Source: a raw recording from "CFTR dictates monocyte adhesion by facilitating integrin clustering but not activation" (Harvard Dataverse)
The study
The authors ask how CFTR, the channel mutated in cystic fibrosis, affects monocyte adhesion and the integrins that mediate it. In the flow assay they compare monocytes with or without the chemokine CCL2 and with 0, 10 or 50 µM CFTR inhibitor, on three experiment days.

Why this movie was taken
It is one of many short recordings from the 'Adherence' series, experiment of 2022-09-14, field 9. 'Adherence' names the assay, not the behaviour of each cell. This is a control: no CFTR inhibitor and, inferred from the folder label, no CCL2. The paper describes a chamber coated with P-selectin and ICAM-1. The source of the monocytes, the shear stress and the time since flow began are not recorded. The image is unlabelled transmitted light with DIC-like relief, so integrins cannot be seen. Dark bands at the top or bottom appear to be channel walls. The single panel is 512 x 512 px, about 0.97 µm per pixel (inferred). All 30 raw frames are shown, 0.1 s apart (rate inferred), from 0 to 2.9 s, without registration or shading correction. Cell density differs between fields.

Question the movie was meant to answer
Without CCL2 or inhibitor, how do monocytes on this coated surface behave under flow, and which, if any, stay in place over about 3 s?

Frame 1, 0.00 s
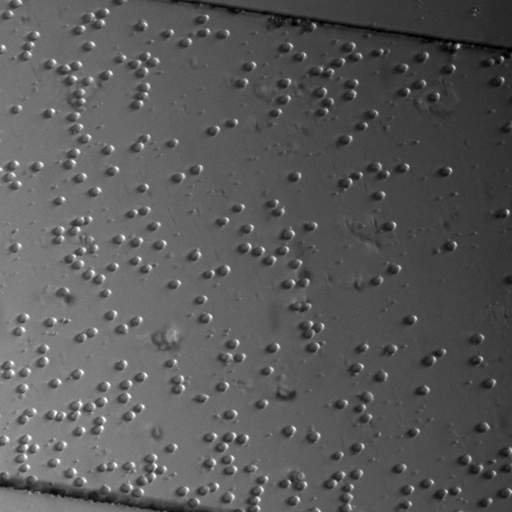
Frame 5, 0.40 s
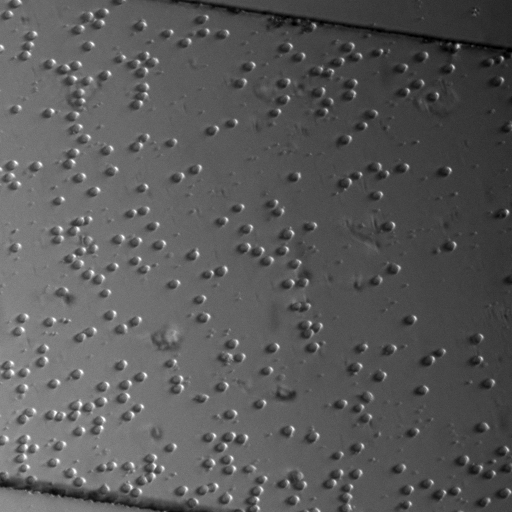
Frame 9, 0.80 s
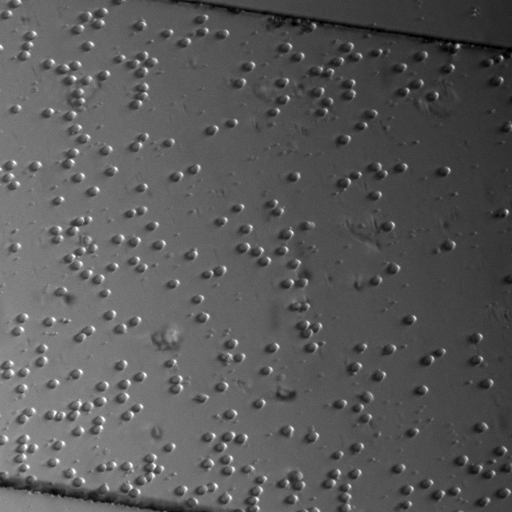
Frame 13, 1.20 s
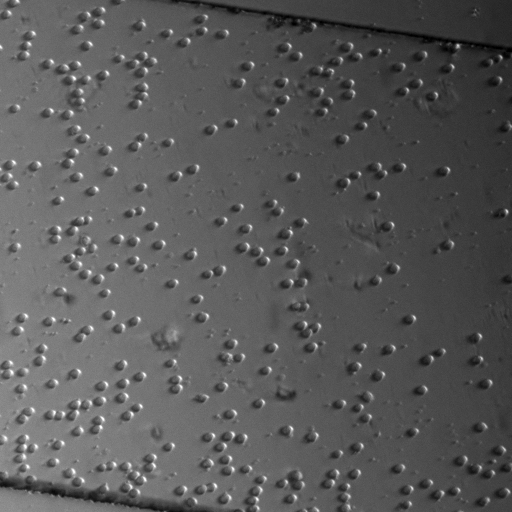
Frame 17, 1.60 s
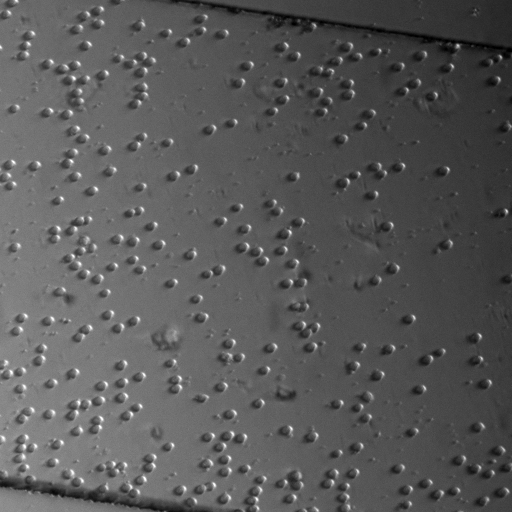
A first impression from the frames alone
Touching pairs of monocytes seem to share one oblique, one-handed orientation relative to the creep direction. Frames: in many isolated pairs the downstream member sits nearer the lower wall and the upstream member nearer the upper wall. The pair axis is tilted very roughly 20-40 degrees to the creep direction, and the opposite diagonal looks rarer. The tilt persists as the pairs creep. The notes mention oblique chains but not this handedness. Established: capture or hydrodynamic shadowing behind a held cell in a straight channel should be mirror-symmetric about the flow. Inference: a one-sided bias would need a cross-stream influence, such as a different flow direction during loading or settling, skewed near-wall flow, a coating gradient, or a handed bias in how monocytes lodge against one another.

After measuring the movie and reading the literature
Tilted cell pairs are probably an optical illusion
Neighbouring immune cells in this flow chamber seem to line up on one diagonal, but their measured centres split evenly (48 pairs against 51); the slanted light-and-shadow of the microscope makes one diagonal look joined, which probably explains the impression.

Three tests could not be run: reversing the flow, truly rotating the chamber (tilts differ by only about 7°), and re-scoring the first reader's choices. The source paper could not be opened.

If monocytes lodged beside one another with a consistent hand, something would have to break the left-right symmetry of a straight channel. The reader thought touching pairs did this: the downstream cell nearer the lower wall, axis tilted 20-40°.

I located 277 cells in frame 1 and tracked them. They creep parallel to the wall (171.7° against -8.5°), so no steady cross-stream drift is visible. By cell centres, pairs closer than 15 px split 48 on the claimed diagonal against 51 on its mirror; the block-bootstrap interval for the claimed share is 0.40-0.57, and frames 15 and 30 give 51/48. None of five other movies shows the bias: 47/49, 98/98, 74/75, 9/17, 6/7. The null is informative: rendered pairs were recovered at every angle, and a planted 75:25 bias was detected in 20 of 20 fields.

Why did it look handed? In this relief contrast each lone cell is a dark and a bright lobe, about 32° from creep; 102 of 103 lone-cell blobs lie on the claimed diagonal. Two cells stacked along that axis tend to read as one joined object. At a middling threshold 42 of 48 pairs on the claimed diagonal merge, against 27 of 51 on the mirror; pooled over three other uninhibited no-CCL2 fields, 195 of 219 against 149 of 222. Rendering the same symmetric centres with the relief mirrored reverses the preference (410/533 v 107/517 becomes 75/533 v 304/517), and removing the relief abolishes it (458/533 v 462/517). So relief is sufficient to create the impression; that it guided this reader is inferred.

Against this: the real difference vanishes at thresholds 10 and 26, and is absent in the two sparse fields (5/9 v 12/19). Small isolated subsets of this movie lean the claimed way (6/1; 15/6, p=0.078), so chance may add to the illusion; another cut-off gives 13/19. Opposite leans also occur (CCL2 field 2, 2/11; NA field 5, 43/62).

The nearest study opened reports downstream capture beside an adherent cell, without handedness about the flow (PMC3281875). The record does not mention pair orientation. Touching pairs show no measurable handedness here, so there is no biology to explain.

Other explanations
1. A true one-handed arrangement (skewed loading flow, coating gradient, handed lodging). For: small isolated subsets in this movie only (6/1; 15/6). Against: 48/51 overall, bootstrap 0.40-0.57, no repeat in 0 of 5 movies, creep parallel to the wall. About 2%.

2. Chance among a few conspicuous isolated pairs. For: 6/1 of only 7 pairs; the same subset in other NA fields is 3/5, 3/4, 3/6. About 10% as the main cause; may well add to the illusion.

3. Detector bias hiding a real asymmetry. Against: recall 1.0 at all angles and a planted 75:25 bias recovered. Rendered pairs used clean backgrounds, and a few real cells are missed by eye. Below 1%.

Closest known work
PMC3281875 (passages opened) is nearest: flow around adherent neutrophil and tumour-cell pairs. Same: where a second cell sits relative to a held one; capture is on the downstream side, not upstream or lateral. Differs: other cells, side view, no handedness about the flow. Nothing new is left here, since no handedness was found.

PMC10097662 (abstract only, a check, not opened): ordinary DIC shear is rectilinear and gives anisotropic contrast. Same: the optical cause. Differs: an instrument paper.

PMC13685610 (passages opened): related study of integrin clustering; nothing on pair orientation in the passages read.

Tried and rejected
Varied pair distance, angle bands, cluster link length, isolation, sub-regions, frames and relief thresholds. Against symmetry but opposite to the claim: CCL2 field 2, 10-50° band, 2/11 (p=0.022); NA field 5, <13 px, 43/62 (p=0.078); not counted among dozens of cuts. Not possible: reversed flow or a truly rotated chamber (tilt differs by only about 7°); rendering with mirrored relief stands in. The reader's downscaled panels were not re-scored blind. Close pairs look more often across than along the flow in dense fields (<15 px, beyond 60° v within 30°: main 40/28, NA field 6 95/46); mirror-symmetric, not the claim, not tested further. Projection, averaging or excerpting cannot cause the impression (single raw frames, all 30 used), but the optical relief can.

